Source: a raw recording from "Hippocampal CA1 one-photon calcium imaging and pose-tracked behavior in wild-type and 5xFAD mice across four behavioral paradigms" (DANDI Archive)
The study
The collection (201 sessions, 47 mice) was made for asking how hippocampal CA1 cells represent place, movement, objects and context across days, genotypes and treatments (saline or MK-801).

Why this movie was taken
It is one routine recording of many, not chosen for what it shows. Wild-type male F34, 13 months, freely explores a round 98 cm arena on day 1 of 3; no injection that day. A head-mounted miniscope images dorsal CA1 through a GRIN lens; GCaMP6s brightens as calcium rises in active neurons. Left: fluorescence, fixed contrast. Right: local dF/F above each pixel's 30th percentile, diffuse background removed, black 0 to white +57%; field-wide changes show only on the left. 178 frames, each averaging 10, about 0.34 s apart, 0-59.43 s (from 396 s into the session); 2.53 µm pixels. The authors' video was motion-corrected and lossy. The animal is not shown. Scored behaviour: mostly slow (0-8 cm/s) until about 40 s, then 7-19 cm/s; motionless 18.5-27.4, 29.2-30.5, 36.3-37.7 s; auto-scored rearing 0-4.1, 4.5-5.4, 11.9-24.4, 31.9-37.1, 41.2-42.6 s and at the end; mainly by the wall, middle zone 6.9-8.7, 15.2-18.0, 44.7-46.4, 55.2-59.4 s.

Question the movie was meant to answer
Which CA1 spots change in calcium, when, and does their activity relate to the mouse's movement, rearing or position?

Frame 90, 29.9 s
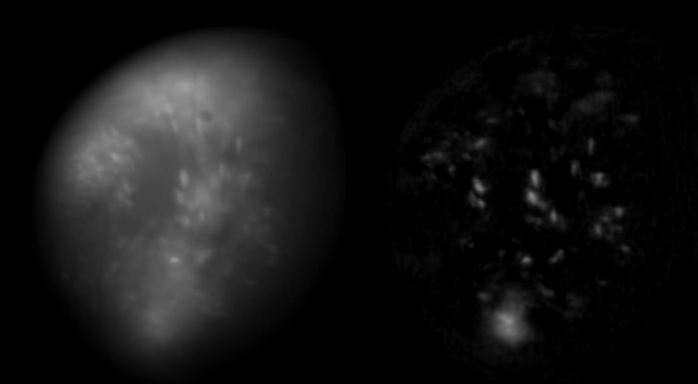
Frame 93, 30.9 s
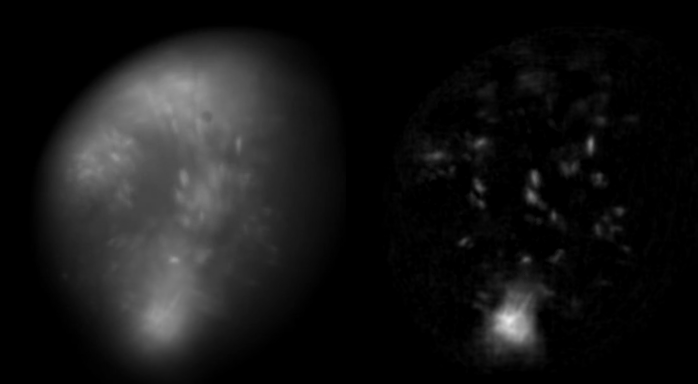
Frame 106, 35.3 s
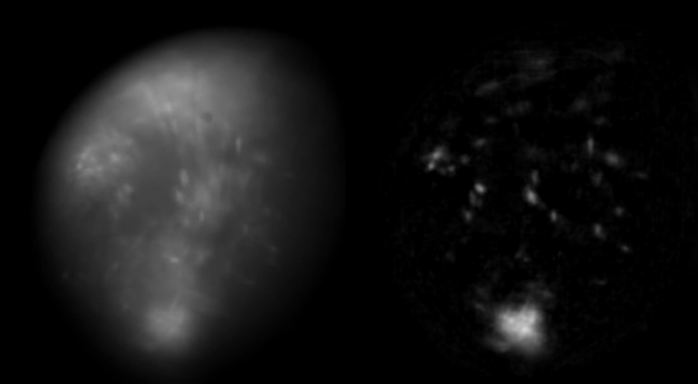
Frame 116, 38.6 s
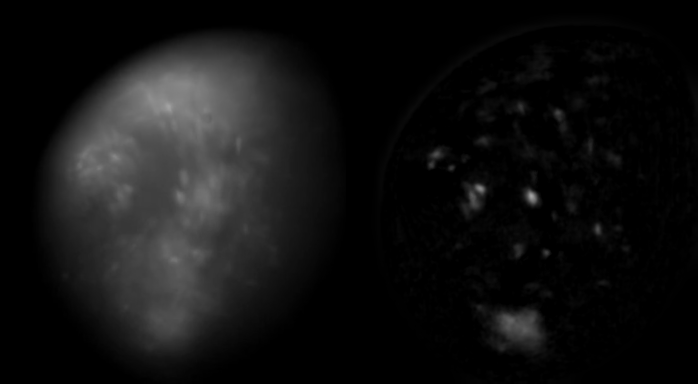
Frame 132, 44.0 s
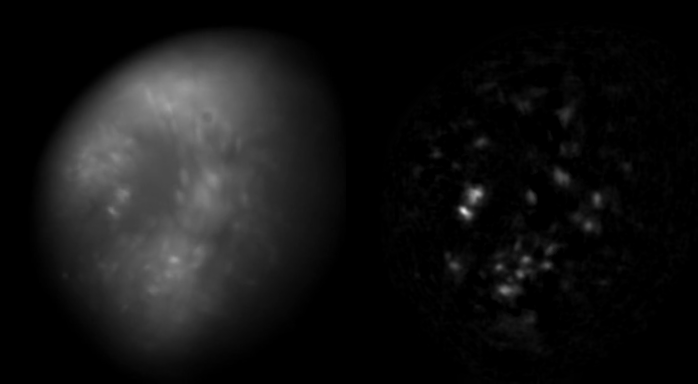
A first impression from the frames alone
Three large slow calcium events arise in neighbouring tissue within about 30 s in a wild-type animal. Seen: broad events start at about 28.5, 43.5 and 55.7 s, all in the lower field, with nothing of this size in the first 28 s. The first rises for over 4 s and lasts about 15 s. The second saturates the display, reaches about 130 µm and outlasts 10 s. The third is still growing at the end. The first starts in near-stillness and the second during running, so no scored behaviour is common to them. Established: ordinary CA1 transients are cell-sized, while expression-related waves have been reported with viral GCaMP (PMC11265795), though broader. Inference: this could be an expression-related excitable focus, hypersynchronous firing or astrocyte calcium. Successive onsets are about 15 and 12 s apart, but three events cannot establish a rhythm. In a wild-type control, such events could bias a 5xFAD comparison.

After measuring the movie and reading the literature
Very bright, slow calcium patches in mouse hippocampus
In a one-minute clip from one healthy, freely moving mouse, three neighbouring patches of hippocampus about 80-140 µm wide lit up far more strongly than any similar-sized area in three other mice; one Alzheimer's-model mouse showed a similar event, but whether these are travelling waves caused by the calcium sensor is untested.

The test that mattered came out mostly against a travelling wave. Half-rise fits suggested spread in three events, but 36% of 285 windows of ordinary activity fit as well as E2 and F01. Only E1 (1 of 4 events) beats them, those windows are smaller than the event, and two fixed sources switching on 0.7 s apart explain 99.7% of E1. Isolated spots showed no gradient in F34.

What remains is real. In wild-type F34, 3 of 3 described patches brighten in the raw panel: E1 peaks at 33.2 s, E2 saturates near 50 s, and E3 is still growing at the end. Their cores are 137, 127 and 81 µm across and peaks are 26-34 SD above each patch's first 28 s. On a measure that dim edges cannot inflate they score 1.75-2.39, against at most 0.69 in F36, F48 and F12. F01, a 5xFAD mouse, scores 4.15; F34's other session scores 1.17 and is equivocal. That is 1 clear counterpart in 5 movies, from one minute each, so no rate or genotype effect follows.

Could the processing have made them? Averaging ten frames (0.34 s) cannot create rises lasting seconds, and the left panel rules out background subtraction. One-photon imaging does project depth into one plane, so several cells, or out-of-focus cells, can look like one patch; this probably inflates size, above all for blurred E1. Saturation hides E2's peak. The excerpt truncates E3 and sets the baseline. Motion was under 1 px.

The cause is untested. The best single explanation, at about 50%, is abnormal prolonged recruitment of neighbouring neurons like the microwaves reported after viral indicator expression (PMC11265795). Region, confinement, duration and vector strength fit, and F01 resolves into cell-sized spots that stay on. Promoter and size differ, propagation is unproven, and the patches are not on the brightest tissue. Strong but normal co-activity (25%) gained ground from the null test. Astrocytes (17%) remain possible because CAG is not neuron-specific, although E2's star exceeds one astrocyte and CA1 astrocyte activity is mostly field-wide (PMC11089000). Kainate-type waves spread across the field (PMC4770289).

E1 begins in stillness and E2 after running starts, so no scored behaviour is common; place was not testable. No source paper was found. I class this as a possible new case of a known kind. Full sessions, cell-type labels and titre controls would decide it; meanwhile large patches deserve screening before cells are compared.

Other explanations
1. Normal strong co-activity of neighbouring cells, blurred by one-photon optics (about 25%). For: no front shown; 68 µm clusters earlier in the movie; F34's other session has a bright cell cluster (1.17). Against: broad amplitude 2.5 or more times the largest in F36, F48 and F12; E1 starts in stillness. Place tuning was not testable (no coordinates).

2. Astrocyte calcium (about 17%). For: CAG is not neuron-specific (established knowledge); seconds-long course; E2 looks star-shaped at frames 158-170; E1 is a blur without visible cells. Against: E2's star is over 100 µm, larger than one astrocyte (established knowledge); CA1 astrocyte activity is mainly field-wide, although local single-cell events occur (PMC11089000); F01 shows soma-like spots.

3. Hypersynchronous or seizure-like discharge (about 7%). For: amplitude. Against: confined; the animal keeps behaving; kainate waves spread across the field for a mean of 31 s (PMC4770289). No field recording.

4. Motion, focus, blood or display artefact (about 1%): opposed by registration and raw-panel amplitude.

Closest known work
Nearest: PMC11265795 (passages opened): CA1, viral GCaMP6, wild-type and disease-model mice, confined plateau-like non-rhythmic waves, 200-300 µm, 5-25 µm/s, two-photon, synapsin promoter; it says other promoters cannot be excluded. Left as new if these are the same thing: CAG promoter in AAV-DJ, one-photon in freely moving 12-13-month-old mice, smaller cores. Travelling movement, its defining feature, is not demonstrated here.
PMC4770289 (passages opened): CA1 miniscope calcium waves in freely moving mice, but after kainate and field-wide.
PMC11089000 (passages opened): CA1 astrocyte GCaMP6s, mostly global, some local events.
PMC10998915 (abstract only): GCaMP6s virus in dentate gyrus induces seizures.
PMC12405281 (abstract opening only): one-photon 5xFAD CA1 imaging; not checked for waves.

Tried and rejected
Raw half-rise speeds of 180-222 µm/s: rejected, scattered light makes distant pixels rise together. Isolated-spot plane fits: no gradient in E1 (7 spots, p=0.56), E2+E3 (p=0.74) or F34's other session (p=0.60); F01 p=0.015 uncorrected. Pixel fits were first read as travelling fronts in E1, E2 and F01; the null test in a check removes E2 and F01, and a two-source model explains E1 equally well (99.7%). The same pixel fits on small ordinary clusters gave R2 0.18-0.31, but the larger null sample has a median of 0.54, so those three controls were unrepresentative. The null is not size-matched: only 1 of 285 windows exceeded 3,000 µm2 (R2 0.35). One wave running from E2 into E3 is neither shown nor excluded (E3 starts about 8 s later). No rhythm from three onsets. Area above 20% dF/F does not discriminate: F48 reaches 211 µm equivalent.

